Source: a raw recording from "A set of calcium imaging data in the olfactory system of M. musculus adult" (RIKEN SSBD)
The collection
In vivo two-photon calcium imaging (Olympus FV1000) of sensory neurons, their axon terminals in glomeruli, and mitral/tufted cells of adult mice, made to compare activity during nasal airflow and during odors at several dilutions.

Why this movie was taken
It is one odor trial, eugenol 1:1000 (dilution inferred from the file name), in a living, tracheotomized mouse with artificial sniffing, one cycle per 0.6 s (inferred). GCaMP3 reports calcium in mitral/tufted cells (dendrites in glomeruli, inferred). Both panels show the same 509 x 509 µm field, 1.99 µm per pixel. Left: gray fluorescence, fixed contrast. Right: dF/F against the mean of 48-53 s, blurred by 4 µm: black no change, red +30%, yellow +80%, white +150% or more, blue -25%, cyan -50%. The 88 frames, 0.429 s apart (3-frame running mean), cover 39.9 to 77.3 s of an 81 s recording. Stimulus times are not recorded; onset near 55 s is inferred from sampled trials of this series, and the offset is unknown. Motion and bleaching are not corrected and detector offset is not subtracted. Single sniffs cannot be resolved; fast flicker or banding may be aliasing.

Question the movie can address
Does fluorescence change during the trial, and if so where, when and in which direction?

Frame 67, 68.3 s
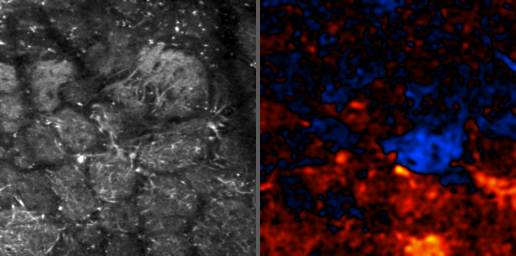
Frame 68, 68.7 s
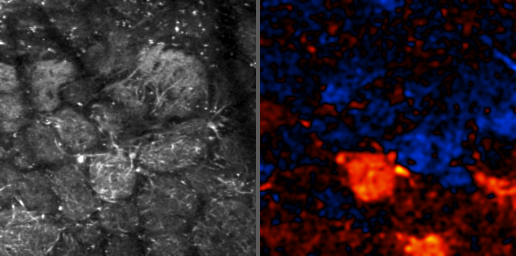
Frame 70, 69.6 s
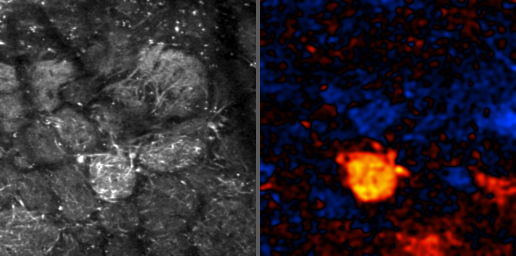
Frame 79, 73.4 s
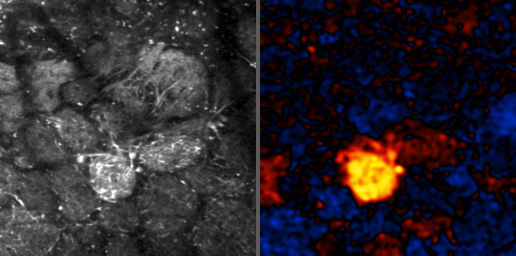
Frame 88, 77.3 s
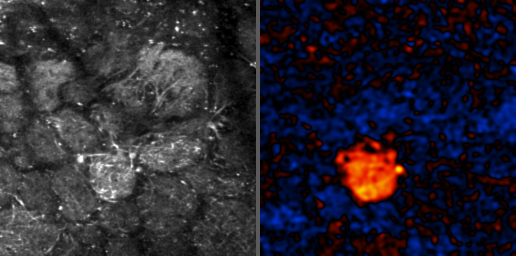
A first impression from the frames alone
A tuft that responded only briefly to odor bursts again when the odor response ends, and keeps going for over 8 s. Seen: this tuft rose with the others at 55.4 s, lost about half its signal by 58.0 s and lay near reference at 67.8 s. It jumped to about +35% in one step at 68.7 s and then held about +60 to 75% until a dip at 77.3 s. My notes record the same jump within about a second in two sister trials, so it is locked to the trial. A simple rebound would be expected to decay, but this one holds a plateau with a 1.5 s beat. Inference: either a self-sustaining intraglomerular network (external tufted cells, gap junctions, glutamate spillover) is released, or airflow drive that the odor had masked returns. Post-odor flow or valve changes are also possible.

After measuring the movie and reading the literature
Smell-processing spot switches back on when odor stops
In all three eugenol trials examined in one mouse's olfactory bulb, a single processing unit lit up briefly when the odor came on, dimmed while the odor lasted, then brightened again about a second after its neighbors' odor responses ended and stayed bright until the films ended more than eight seconds later.

The tests that would name the cause cannot be run: there is no blank trial, airflow record, odor sensor or sensory-terminal movie of this field. What follows is one glomerulus, three trials, one odor dilution.

Mitral and tufted cells send tufts into glomeruli, each fed by one class of sensory neuron. Most active glomeruli here rise near 55.5 s and fall at about 67.5-67.9 s, which I take as odor on and off. One round glomerulus differs. In the main movie it peaks at +130%, sinks to +31% while neighbours stay high, drops to +6% as they switch off, then climbs to about +91% until the film ends. Sister trials plateau at +105% and +90%; the climb follows the neighbours' half-fall by 0.8-1.0 s. An unbiased map finds exactly one such region, in the same place, in 3 of 3 trials. Drift, duplicates and saturation do not explain it, nor can a 3-frame mean or aliasing. The observation stands, except that the climb takes 1.6-1.7 s rather than one step and the plateau sags slowly. The excerpt hides how it ends.

The reader's 1.5 s beat is probably the 0.6 s sniff seen by a slow scan: 0.662 Hz fitted, implying 0.599 s. Its amplitude in this glomerulus roughly doubles after odor, and its phase, shifted 35-43 degrees during odor, returns to within 13 degrees of the pre-odor phase. Quiet neighbours keep their beat, so a large flow change is unlikely.

Two measurements weaken a purely sniff-driven reading. As a fraction of current brightness the beat is unchanged, 2.6-3.4% before and 3.0-3.2% after, so simple scaling would also give the larger amplitude and restored phase. Per unit of added signal it is about half that of odor-driven glomeruli, 2.6-3.6% against 4.3-8.3%. Part of the plateau may therefore be tonic.

I give sniff-gated drive about 58%: a trace of eugenol on a sensitive glomerulus that strong odor had suppressed (33%), or airflow drive with raised gain (25%). A self-sustaining network keeps 27%, and a flow or contaminant change 10%. Rising-then-falling concentration curves are common in such glomeruli (PMC11908152), but no dilution series was available to test this one.

The nearest paper I opened, PMC3578271, reports OFF responses in 2% of 91 responding glomerular regions; mitral off-responses (PMC4219419) and responses to concentration decrements (PMC6397952) are known too. What is left as new is a single tuft with an ON transient and a long OFF plateau carrying a sniff-period beat. The source paper could not be opened. Stopping airflow at odor offset, with an odor sensor in place, is the simplest decisive test.

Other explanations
1. Self-sustaining or persistently depolarised intraglomerular network, about 27%. For: plateau to film end; one glomerulus only (3/3); added beat per dF/F about half the odor-driven value. Against: rhythm still grows in absolute terms, and the slow 1.6-1.7 s climb is not a burst-like step. A network entrained by normal sniff input fits everything measured.
2. Flow, valve or contaminant change at odor offset, about 10%. For: no record. Against: beat in neighbours unchanged pre to post (sup 4.0-4.4 to 4.2-5.0%, botL 3.0-3.2 to 2.2-3.1%, botR 2.8-3.0 to 2.6-3.1%), so a large flow change is unlikely; a contaminant seen by one receptor is not excluded.
3. Post-inhibitory rebound alone, about 4%. For: dims while neighbours are active. Against: no decay; a neighbour actually suppressed to -23 to -30% recovers only to +7 to +12%.
4. Motion, focus, bleaching, averaging or display, about 1%. In-plane drift at most 0.3 px, background ROI about 0, 3/3 trials at one place. The 3-frame mean blurs times by about one frame and attenuates the beat; it cannot make a plateau. Aliasing makes the beat slow, not the plateau. Excerpting hides how it ends and anything before 39.9 s.

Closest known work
NEAREST, opened: PMC3578271 (passages read): OFF responses locked to odor offset in 2% of 91 responding glomerular regions and 3% of juxtaglomerular cells, mouse. Same: an OFF glomerulus. Differs: described as a transient calcium increase, in juxtaglomerular cells. Left as new: one M/T tuft with ON transient plus an OFF plateau lasting to film end, with a sniff-period beat at the pre-odor phase.
PMC4219419 (passages read): 15 s odors; mitral cells occasionally show off-responses, external tufted cells none in almost 1000 pairs. Differs: single cells.
PMC6397952 (passages read): M/T cells responding to concentration decrements. Differs: unit spikes, per sniff.
PMC11908152 (passages read): nearly half of M/T glomeruli have rising-then-falling concentration curves; no text on offset or rebound found.
PMC8059884 (passages read): glutamate input may be transient or outlast odor. PMC5719977, PMC7335155, PMC12236928: searched for offset/rebound terms, nothing relevant. PMC7378796: abstract opening only, sniff-locking.
Recalled, not opened: Patterson 2013 odor afterimage; Lecoq 2009 peripheral adaptation.

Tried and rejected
My own first argument, that the plateau is as sniff-modulated as odor responses (beat/mean 0.061-0.068 against about 0.05-0.085), did not subtract the pre-odor beat; after subtraction it is about half, so it is withdrawn. Single-step jump: rejected. Last-frame dip as a feature: rejected, not shared. Motion, splicing, saturation: rejected. A high-pass frequency search on the core gave a spurious 0.3 Hz peak, replaced by windowed fits. ROIs first placed by hand missed several glomeruli and were re-placed for checks. Phase shifts during odor vary between glomeruli, including opposite signs (botL +33 to +52 deg, core -35 to -43 deg), so odor phase is not a single common shift.

